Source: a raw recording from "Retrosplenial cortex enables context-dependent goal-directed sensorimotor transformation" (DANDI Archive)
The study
Thirsty head-fixed mice learn to lick for water within 1 s of a 3 ms single-whisker deflection, but only under one of two background noises, which alternate every 20 trials; licking after a 10 ms tone is always rewarded. The authors ask how context changes cortical activity flow from sensation to movement.

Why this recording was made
It is one of many, across mice, contexts, laser sessions and calcium-insensitive controls; it was not chosen for what it shows. Awake mouse PB185, left dorsal cortex, widefield through the skull; no laser listed. jRGECO1a (line inferred): brighter means more population calcium, but blood volume also alters brightness. One dF/F panel, each pixel's 25th percentile subtracted, -3.6% black to +9.1% white; no haemodynamic, motion or bleaching correction. Anterior right, lateral up, midline bottom; top right corner lies outside the brain and can flicker. Pixels 27.8 µm; 0.15 s per frame (15 averaged), 0-29.85 s. Events: whisker 2.9 s (brown noise, rewarded), lick ~3.7 s; whisker 11.9 s, lick ~12.6 s; tone 22.1 s (pink noise, whisker unrewarded), lick ~22.8 s; all three got water. Other movements are unlisted; single cells are unresolved.

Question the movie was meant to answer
Does cortical brightness change around each stimulus and lick, where and when, and do whisker and tone trials differ?

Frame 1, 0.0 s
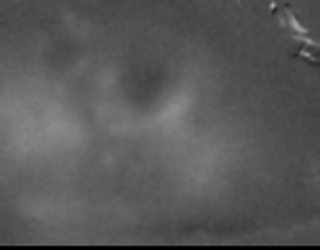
The left dorsal cortex of an awake, thirsty mouse is in ongoing, unevenly distributed activity almost three seconds before the first whisker deflection. jRGECO1a reports calcium entering neurons as they fire, summed here over many cell bodies and their processes, so each patch is a population rather than a cell. From other work, whisker signals travel from brainstem through thalamus to the barrel cortex, then to secondary somatosensory and whisker motor cortex. Licking recruits frontal, tongue and jaw motor areas, and tones reach auditory cortex, whose dorsal part should lie at the posterolateral margin of this view. The experiment asks how background noise, by setting what a whisker touch is worth, changes this route from sensation to licking.

At present the posterior cortex, probably visual and neighbouring association areas, is moderately above its own low baseline, by about 3%, as are a curved band medial and anterior to a quieter central-lateral patch, probably within somatosensory cortex, and a weaker zone anterior and medial to that band, probably sensorimotor. The far anterior cortex is near baseline. This pattern could reflect arousal or unlisted whisking and posture changes; with no haemodynamic correction, blood volume may also contribute. One frame cannot separate these, nor tell whether this state will last.

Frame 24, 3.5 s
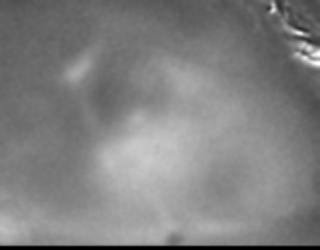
Within about 0.25 s of the whisker deflection at 2.9 s, a small spot probably within barrel cortex lights up weakly, and a broad dorsal activation then builds before the lick at about 3.7 s. The spot stands out by well under 1% at 3.0 s and is gone by 3.15 s, fitting a brief volley from one whisker, though ongoing activity of that size makes a single case weak. A band bordering barrel cortex and the medial-central zone, probably limb and trunk somatosensory cortex with adjoining motor cortex, strengthens from 3.0 s. From 3.3 s frontal and midline cortex join, and by 3.5 s the medial-central zone is strongest, at about 6%, with a narrow posterolateral patch also active while part of central-lateral somatosensory cortex lags.

This later rise probably mixes the decision, lick preparation and early body or face movement. Its midline and frontal parts are less certainly calcium: mice with a calcium-insensitive red protein also brighten there during this kind of task, though less (PMC8285666). The medial-central focus is stronger and more local, so neuronal firing probably dominates it.

Before the touch, activity kept shifting, and posterior cortex fell below its baseline from about 1.7 s and again just before 2.9 s, with partial recovery between. The touch met a cortex that was quiet posteriorly and only modestly active elsewhere.

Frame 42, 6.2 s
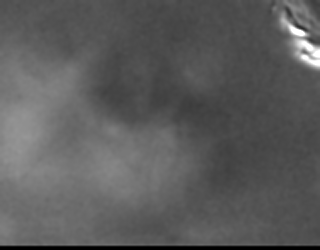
Cortical activity outlasts the touch and first lick, then subsides region by region. The medial-central zone, probably limb and trunk somatosensory cortex with adjoining motor cortex, first reaches the display ceiling of about 9% near 4.1 s, partly relaxes by 4.2 to 4.35 s, then returns to the ceiling repeatedly between 4.5 and 5.6 s, so its true peak cannot be timed. Its strongest point shifts between an anterolateral and a posteromedial focus, perhaps forelimb and hindlimb or trunk populations. jRGECO1a half-decays in about 0.4 s in mouse cortex (PMC4846379), so this probably reflects renewed firing, perhaps from posture or limb movement and its feedback during drinking. Central-lateral somatosensory cortex stays weaker.

An anterior midline strip is strongest from about 4.1 to 4.8 s. It could be medial frontal cortex, but the midline is also where calcium-insensitive fluorescence can rise during behaviour, so blood or motion may supply much of it. It and the broader frontal rise fade by 5.4 s while the medial-central zone is still near its ceiling, so these areas do not share one time course. Posterior cortex, probably visual or association, rises briefly from 5.55 to 5.9 s, perhaps with arousal or unlisted movement.

By 6.2 s anterior cortex is near baseline, with weak medial-central and posterior activity remaining. Falling calcium probably dominates, but delayed blood-volume increase could deepen the drop.

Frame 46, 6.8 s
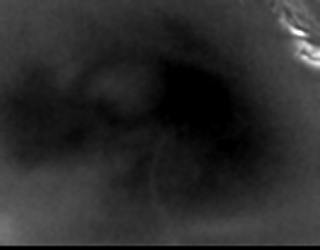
Most of the dorsal cortex now drops into a low-activity state, in stages rather than all at once. Frontolateral cortex, probably orofacial sensorimotor with adjoining motor cortex, starts falling by 6.3 s and deepens to at least the display floor, about 3.6% below its own baseline. The medial-central zone has been declining since before 6.2 s but stays above its surroundings, reaching its baseline near 6.5 s before sinking well below it. Posterior cortex, also already declining, drops sharply between 6.6 and 6.8 s. A posterior midline strip, possibly retrosplenial, dips at 6.3 to 6.5 s but partly recovers, so this is not a uniform loss of light.

Within central-lateral somatosensory cortex, a small island brightens slightly at 6.6 s while its neighbours dim, perhaps from whisker or face input.

Populations probably fire less together, letting calcium clear, perhaps as drinking or movement ends, though neither is listed. Speed alone does not show this, since calcium-insensitive fluorescence can also dim within a few tenths of a second. The sharply bounded patches and the island are better evidence for neuronal change, because blood and motion usually dim the cortex smoothly or along vessels; both could still deepen the trough.

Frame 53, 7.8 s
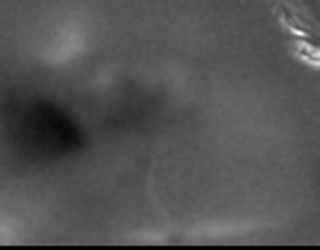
The low-activity state proves to be a brief trough that begins in frontolateral orofacial cortex, spreads outward, and lifts from the front and medial side backward, rather than the cortex settling after the lick. Within about 0.15 to 0.3 s of its start near 6.5 s it reaches central-lateral somatosensory, anterior and much of posterior cortex, and by 6.9 to 7.0 s it swallows the small island that had held out. Only the far posterior edge follows later, by 7.2 s. The recovery has the clearer direction: frontal and medial-central cortex rise by 7.2 s, central-lateral cortex by about 7.7 s, while posterior cortex, probably visual, is still low at 7.8 s.

Populations probably stopped firing together and then resumed in sequence, perhaps as in the travelling slow waves described in quiet wakefulness and sleep. This weakens my earlier link to drinking ending. The sharp borders and ordered recovery favour neuronal change over blood volume as the main cause, though blood could still contribute.

A posterolateral patch, possibly higher visual or auditory cortex, is active from 7.4 s and strongest near 7.7 s, and the anterior midline strip also strengthens. Neither follows a listed event.

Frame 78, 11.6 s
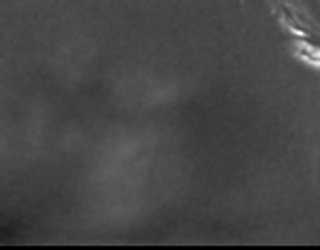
Between trials the cortex keeps switching small populations on and off, with no touch, tone or listed lick to drive it. Posterior cortex, probably visual, largely recovers by 8.4 s, falls again by 9.6 s, rises modestly by 10.9 s and is near baseline at 11.6 s. The trough therefore recurs, which fits spontaneous state fluctuations, though unlisted movement could contribute. The medial-central zone is active at 9.0 s and fades by 9.6 s. In central-lateral somatosensory cortex, a patch active at 10.4 s has a quiet core ringed by small active spots at 10.9 s, perhaps shifting whisker or face input.

The anterior midline strip fades by 9.0 s while a vessel joining it turns from bright to dark, so my medial frontal reading may partly reflect sinus blood volume or motion.

At 11.6 s, just before the second touch, frontal cortex is quiet, with weak medial-central activity and a low posterior midline corner.

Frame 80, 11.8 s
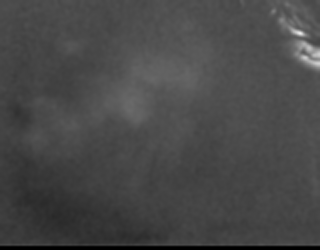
Activity moves away from the medial-central zone and into central-lateral somatosensory cortex, right around the second touch at about 11.9 s. The medial-central zone, probably limb and trunk cortex, shrinks from its midline side at 11.7 s as a low-activity patch extends forward from the posterior midline corner, and by 11.8 s it is close to baseline. The low patch is then shallower and lies posteromedially, so this is probably another brief spontaneous lull.

Meanwhile a focal central patch and a band anterolateral to it strengthen, probably in whisker and face somatosensory cortex, and the quiet frontal cortex returns toward baseline. If this frame's 0.15 s average runs forward from its label, it includes the deflection, and the patch could hold the first barrel cortex response. However, weaker activity was already shifting through this region beforehand, and the rise is broader than one whisker's first response would predict, so ongoing activity or whisking explains it equally well. The next frames should help separate these.

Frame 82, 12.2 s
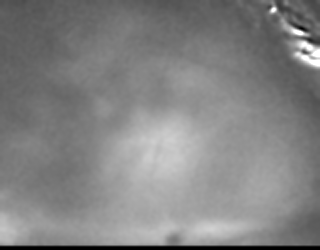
Barrel cortex now probably answers the second touch, and a broad activation follows within 0.15 s, about 0.4 s before the lick at about 12.6 s. At 12.0 s, within about 0.25 s of the deflection, a compact spot in central-lateral somatosensory cortex stands out by about 1% against a broader rise. It lies roughly 1 mm posterior to the patch seen at 11.8 s, which persists, so that earlier patch was probably ongoing activity. The weaker spot after the first touch lay at the same place, and a touch in another recording of this mouse, without a lick, lit it too. That repeat makes a one-whisker barrel response likely, although this site also lit at 9.0 s with no listed touch. Weaker anterior and lateral rises could be secondary somatosensory or other whisker and face targets.

By 12.2 s the spot has faded to a remnant, while the medial-central zone becomes strongest, at about 6%, and frontal and midline cortex rise too. Activity thus passes from a probable sensory focus to areas also active before the first lick, probably reflecting lick preparation and early body movement. The frontal and midline rise begins with a change beyond the brain edge at 12.0 s, so motion or sinus blood may supply part of it.

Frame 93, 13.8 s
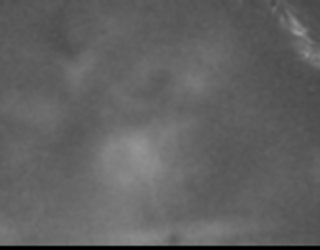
The cortical response is strongest around and just after the lick at about 12.6 s, is then sustained, and shuts down within half a second after 13.5 s. From 12.6 to 12.8 s the medial-central zone brightens at its anterolateral side, probably forelimb cortex, and extends around a quieter core, while frontal cortex peaks near 12.75 s and posterior cortex stays low. By 12.9 s the anterolateral arm has a distinct focus, possibly mouth or face somatosensory cortex driven by licking and water, while the medial-central maximum returns posteromedially. Posterolateral spots, perhaps auditory or higher visual, also flare at 12.8 s; valve or lick sounds could contribute, but none is listed.

Frontal cortex, the anterolateral focus and the midline strip fade from 12.9 to 13.5 s, leaving the medial-central zone at 7 to 8% and well defined, as in the first trial. It then drops sharply, leaving a weak posterior remnant at 13.8 s. Its neurons probably stop firing together, and the fall is about as fast as jRGECO1a can clear.

The first trial held this zone near the display ceiling for more than 2.5 s after touch, against about 1.6 s here, so its duration probably tracks variable movement or posture rather than the touch itself. Motion or blood may still exaggerate the midline flare.

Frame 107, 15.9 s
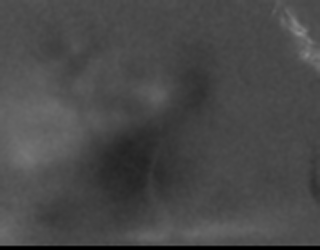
The cortex has left the second trial's response and returned to local, shifting activity, now with posterior and medial-central areas in opposite states. The medial-central remnant is gone by 14.1 s, and by 14.8 s most of the cortex is low. Posterior cortex, probably visual, stays active until then, falls by 15.2 s and recovers by 15.6 s. Small central-lateral populations flicker on, and a posterolateral patch flares at 15.2 s, without a listed event.

From 15.6 to 15.9 s the medial-central zone drops well below its baseline, with an arm reaching anterolaterally. This resembles the zone active after the lick, suggesting that probable limb, trunk and face populations also fall quiet together. Delayed blood flow to recently active tissue could dim the same territory, but the fall comes about two seconds after the response ended and is confined to this territory while posterior cortex stays active, which favours less firing.

Posterior cortex dips before medial-central cortex here, whereas the earlier trough began in orofacial cortex, so these lulls do not follow one fixed order.

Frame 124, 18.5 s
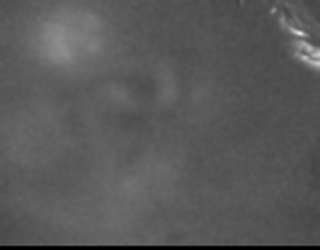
With no listed stimulus or lick, the cortex now switches between central-lateral and medial-central populations. Posterior cortex, probably visual, drops sharply by 16.2 s, and at 16.4 s a central-lateral patch, probably whisker or face somatosensory, flashes for a single 0.15 s frame. A medial band, possibly retrosplenial, brightens at 16.65 s, and by 16.8 s the previously low medial-central zone has rebounded to nearly 3%, with two arms enclosing a now quiet central-lateral core; it is back at baseline by 17.1 s. Central-lateral activity returns by 17.1 s and extends anteriorly by 17.6 s, before a medial-central pulse of similar strength, again around a quiet core, builds at 18.0 and peaks near 18.15 s.

The same limb, trunk and face territory probably fires together, perhaps with posture or whisking, while neighbouring whisker populations are less active, through different input or inhibition. This weakens my earlier lick reading: a similar pattern needs no listed trial event. Opposite changes in neighbouring patches argue against blood volume alone, but the brain edge flashes with both pulses, so movement, and some movement artefact, is likely.

A posterolateral patch, possibly auditory or higher visual, is active at 17.6 s, partly fades, then returns at 18.5 s, so it does not need a tone. Elsewhere activity is modest.

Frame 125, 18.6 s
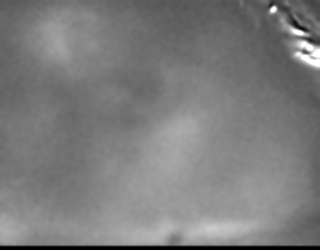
Frontal, midline and medial-central areas brighten together within one 0.15 s step, more than 3 s before the tone and with no listed touch or lick. Frontal cortex, near baseline at 18.5 s, rises by roughly 2.5 to 3%. The strongest parts are the anterior midline strip, the posterior midline corner and a band running anterolaterally from the medial-central zone, probably limb and trunk sensorimotor cortex. The central-lateral core, probably whisker somatosensory, rises less and stays comparatively quiet, while the posterolateral patch rises only with its surroundings.

The mouse has probably begun an unlisted movement or had a jolt of arousal; in other work, movement engages the whole dorsal cortex (PMC8324299). The pattern resembles the frontal and midline rise around both rewarded licks, which weakens any reading of that rise as specific to the touch or lick decision. Not all of it need be calcium. Brightness beyond the brain edge jumps too, and a mouse of this study with calcium-insensitive fluorescence shows the same step, strongest along the midline and posterior corner. The anterolateral medial-central band is local and absent from that control, so it is the better evidence for firing.

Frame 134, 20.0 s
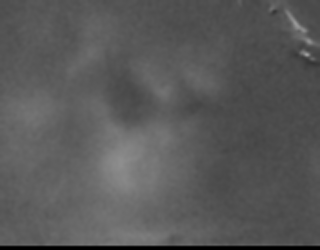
The unlisted activation at 18.6 s develops into a strong burst centred on the medial-central zone, probably limb and trunk sensorimotor cortex, then collapses about two seconds before the tone. By 18.9 s this zone stands far above the broad rise, and it peaks around 19.1 to 19.2 s at roughly 7 to 8% above its baseline. Frontal cortex and the midline strip fade by 19.5 s while the zone remains strong. It then roughly halves by 19.8 s, as expected if firing stops and jRGECO1a decays, leaving a weak posterior remnant at 20.0 s.

The same order followed the second lick, so this sequence needs no listed touch, tone or lick. It probably accompanies limb, trunk or posture movement with sensory feedback, although an unlisted lick remains possible. The edge beyond the brain turns from bright to dark while the zone stays active, which argues against motion alone.

By 20.0 s the central-lateral core is near baseline beside two small, weakly active anterior patches, probably whisker or face populations. Frontal cortex is quiet again.

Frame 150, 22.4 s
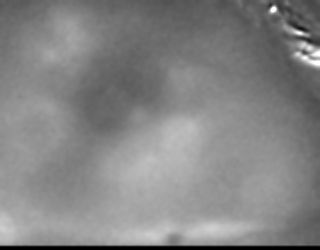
The tone at 22.1 s first drives a posterolateral focus, probably auditory cortex, and one 0.15 s step later the dorsal cortex switches to broad activation, still before the lick at about 22.8 s. At 22.2 s this focus jumps by about 4%, its largest step of the recording so far, from near baseline at 21.9 s, while the medial-central zone is only starting to rise. A tone in another recording of this mouse, without a lick, lit the same place at the same delay. Earlier flares there without tones show that it is also spontaneously active, but this time-locked repeat makes an auditory response likely.

By 22.4 s the medial-central zone, probably limb and trunk sensorimotor cortex, has risen from below baseline to roughly 5%, with frontal cortex and the midline strip also up. This resembles both touch trials and the unlisted burst, so it probably reflects arousal, lick preparation or early movement more than the sound itself. A flash beyond the brain edge from 22.2 s means motion or blood may contribute, especially at the midline. The central-lateral core, probably whisker cortex, stays much quieter, without the compact barrel spot that followed touch.

Before the tone, central-lateral cortex fell focally to near the display floor at 21.1 s, then partly recovered. Posterior cortex, probably visual, strengthened from 20.4 to 22.1 s, so its activity did not begin as a tone response.

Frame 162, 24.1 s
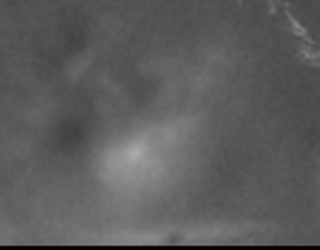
Around the rewarded lick at about 22.8 s, the tone response narrows onto the medial-central zone, peaks, then subsides, leaving this zone active last. The posterolateral focus largely fades by 22.6 s; such a brief rise fits an auditory response, though much of posterior cortex dims with it. By 22.9 s the medial-central zone, probably limb and trunk sensorimotor cortex, strengthens, joined by an anterolateral band that may include mouth and face cortex engaged by licking. The zone peaks between 23.1 and 23.3 s at roughly 8%, its maximum moving from an anterolateral to a posteromedial focus, then declines steadily. It shrinks to foci by 23.6 s and spreads again more dimly at 23.7 to 23.9 s, a change of pattern within a falling signal, perhaps as different limb or trunk populations take over during posture or drinking movements.

Frontal cortex is near baseline by 23.9 to 24.1 s, while a medial-central remnant persists. Touch trials and the unlisted burst ended in the same order, so this late phase probably reflects movement and feedback rather than stimulus type. The midline flare rises as the area beyond the brain edge darkens and falls as it recovers, so motion or sinus blood may inflate it; the medial-central zone outlasts both.

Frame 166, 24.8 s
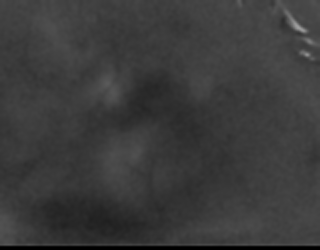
The tone trial's late response ends as the medial-central zone, probably limb and trunk sensorimotor cortex, falls from about 5% to near baseline in 0.6 s. Its anterolateral extension goes first, by 24.4 s, leaving a shrinking posterior core, as after the second lick and the unlisted burst. Its neurons probably stop firing together. The fall seems fast for jRGECO1a clearance alone, and fine branching vessels now stand out darkly across the zone, so delayed blood-volume increase may deepen it.

Other populations do not follow. A posterolateral patch overlapping the focus that answered the tone flares again as a curved band at 24.3 to 24.4 s and fades by 24.8 s. Coming more than 2 s after the tone, this flare is not the sensory response itself, so probable auditory cortex or its higher visual neighbours also fire for other reasons, perhaps sounds or movements of the mouse. As most cortex drops slightly below baseline, small central-lateral spots flicker on, probably whisker or face populations. By 24.8 s their neighbours and posteromedial cortex, possibly retrosplenial, have fallen lowest, resembling the earlier spontaneous lulls.

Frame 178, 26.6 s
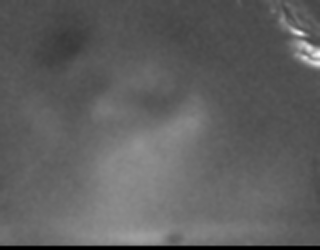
The cortex deepens into its post-trial lull, then recovers region by region and enters another activation with no listed stimulus or lick. Posteromedial cortex, possibly retrosplenial, reaches the display floor at 25.1 s but has largely recovered by 25.4 s. So local a trough probably includes a pause in firing, although blood or motion can change midline brightness as quickly. A vessel in the medial-central zone that was dark at 24.8 s is bright by 25.9 s, fitting a reversal of the suspected blood-volume increase, or slight motion.

Activity then passes from a central-lateral patch at 25.9 s, probably whisker or face cortex, to posterior cortex, probably visual, at 26.3 s. A posteromedial band brightens from 26.3 to 26.4 s while the medial-central zone is still below 1%. By 26.6 s that zone, probably limb and trunk sensorimotor cortex, has risen to about 3%, with its anterolateral arm again bordering a quieter core. The same order, posteromedial then medial-central, preceded the pulse at 16.8 s, so retrosplenial populations may be engaged first. Frontolateral cortex barely joins, unlike at 18.6 s, so this network can activate without a broad frontal rise. Unlisted movement is likely; the flash beyond the brain edge leaves motion possible.

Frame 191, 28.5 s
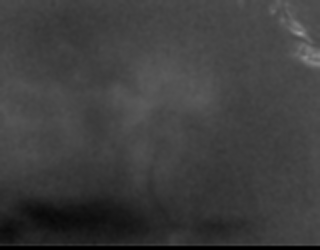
The medial-central zone, probably limb and trunk sensorimotor cortex, switches on twice in brief pulses about 1.6 s apart, with no listed stimulus or lick. The first falls from about 3% to near 1% between 26.6 and 26.9 s; the second peaks at 28.2 s and nears baseline by 28.5 s. Such falls are fast for jRGECO1a clearance alone. A posteromedial band, possibly retrosplenial, again brightens first, from 27.9 s. Both pulses coincide with flashes beyond the brain edge, so unlisted movement is likely, through sensorimotor firing, optical artefact or both.

Between pulses, small central-lateral populations, probably whisker or face, take over. A compact spot at 27.2 s gives way by 27.6 s to a ring with a quiet core. This spot lies more than 1.5 mm anterior to the one that followed touch at 12.0 s, so it is a different population, probably other whiskers or the face. It shows that compact foci arise without a listed touch, but not that the touch site fires in the same way.

Posteromedial cortex dips at 27.2 s, recovers by 27.9 s, then drops deeply by 28.5 s, its corner already low during the second pulse. Less shared firing is possible, but the dark band runs along the midline and a vessel is newly dark, so blood volume or motion probably contributes.

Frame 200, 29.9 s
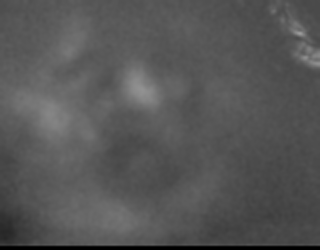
The recording ends with posterior and central-lateral populations active while the medial-central zone stays near baseline, with no listed stimulus or lick. Posteromedial cortex, possibly retrosplenial, rebounds from its deep trough within 0.3 s; a firing pause would fit, but blood or motion can change midline brightness this fast, so speed does not decide. Activity then shifts laterally into posterior cortex, probably visual, which broadens to about 3% by 29.4 s before breaking up as a posteromedial strip returns.

In central-lateral cortex, probably whisker or face, a quiet core ringed by activity at 28.9 s gives way to shifting foci, and by 29.9 s a compact focus fills roughly the former core, about 1 mm anterior to the site that followed touch. Neighbouring populations probably take turns, through whisking input or local inhibition. The steady brain edge argues against motion.

Across these three trials, the first responses differ: a small barrel spot follows both touches, weakly after the first, and a posterolateral auditory focus follows the tone. All three then share a medial-central and frontal rise that also occurs spontaneously. Both sensory sites also light without listed stimuli, so the timing and repeat carry the argument, and single trials cannot establish a context effect.

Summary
In a behaving mouse, touch or sound reaches a dorsal cortex already carrying signals about body state and movement. jRGECO1a here reports their summed population calcium. Before the first touch, posterior, probably visual, cortex fluctuated and was low by 2.9 s. The earliest responses differed by sense: a small spot, probably barrel cortex, after touch (faint at 3.0 s, clear at 12.0 s), and a posterolateral focus, probably auditory cortex, after the tone (22.2 s). Within 0.15 to 0.5 s frontal, midline and medial-central cortex brightened in every trial. The medial-central zone, probably limb and trunk sensorimotor cortex, outlasted frontal activity: at the display ceiling repeatedly from 4.1 to 5.6 s, sustained from 12.2 to 13.5 s, and peaking near 23.2 s, before dropping sharply. Local lulls followed, including a trough from about 6.5 s that began in orofacial cortex and lifted from front to back by about 8 s. Without listed events, a comparable burst began at 18.6 s, peaked near 19.2 s and collapsed by 20.0 s; shorter pulses came at 16.8, 18.2, 26.6 and 28.2 s. Movement and arousal probably drive much of this; blood volume and motion probably supply part of the broad frontal and midline rise.

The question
Yes for timing, partly for stimulus differences. Brightness rises around all three stimulus-lick sequences, in medial-central, frontal and midline cortex, before each listed lick and persisting after it. Whisker and tone trials differ in the first 0.25 s: a spot at one barrel site after both touches but not the tone, and an auditory focus in the first full frame after the tone but neither touch. Both recur in another recording of this mouse without licks, so they do not depend on licking, but each site also lights at times without a listed stimulus. The later phase does not clearly separate trial types, and the 18.6 s burst shows that it needs no listed event. A mouse with calcium-insensitive fluorescence also brightened by several percent along the midline around a rewarded tone, less over anterior motor cortex and without local foci, so the medial-central excess and sensory foci are the safest calcium signals. All trials were rewarded, and stimulus type changes together with noise context, so context effects cannot be judged.

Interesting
1. Different senses enter at different sites but lead within 0.15 to 0.5 s to one medial-central activation, which also arises alone at 18.6 s and, in another recording of this mouse, after a tone with no lick. One movement or arousal network may serve all of them. The resemblance is clear, the cause moderately likely. Test by aligning calcium to videoed limb, whisker and tongue movements and pupil, subtracting calcium-insensitive controls.

2. Before the short pulses at 16.8, 26.6 and 28.2 s, a posteromedial, possibly retrosplenial, band brightens one or two frames ahead of the medial-central zone. Retrosplenial populations may engage first when the mouse shifts posture or state. Three cases near a blood-sensitive midline give low to moderate confidence. Test with haemodynamic-corrected imaging at full frame rate and paired recordings from both areas.

3. The trough at about 6.5 to 8 s starts in orofacial cortex, spreads both forward and backward, and recovers from frontal to posterior cortex, although later lulls follow other orders. It could be a travelling down-state in a waking mouse. Confidence is low to moderate. Test with multisite electrophysiology alongside imaging and pupil measurement.

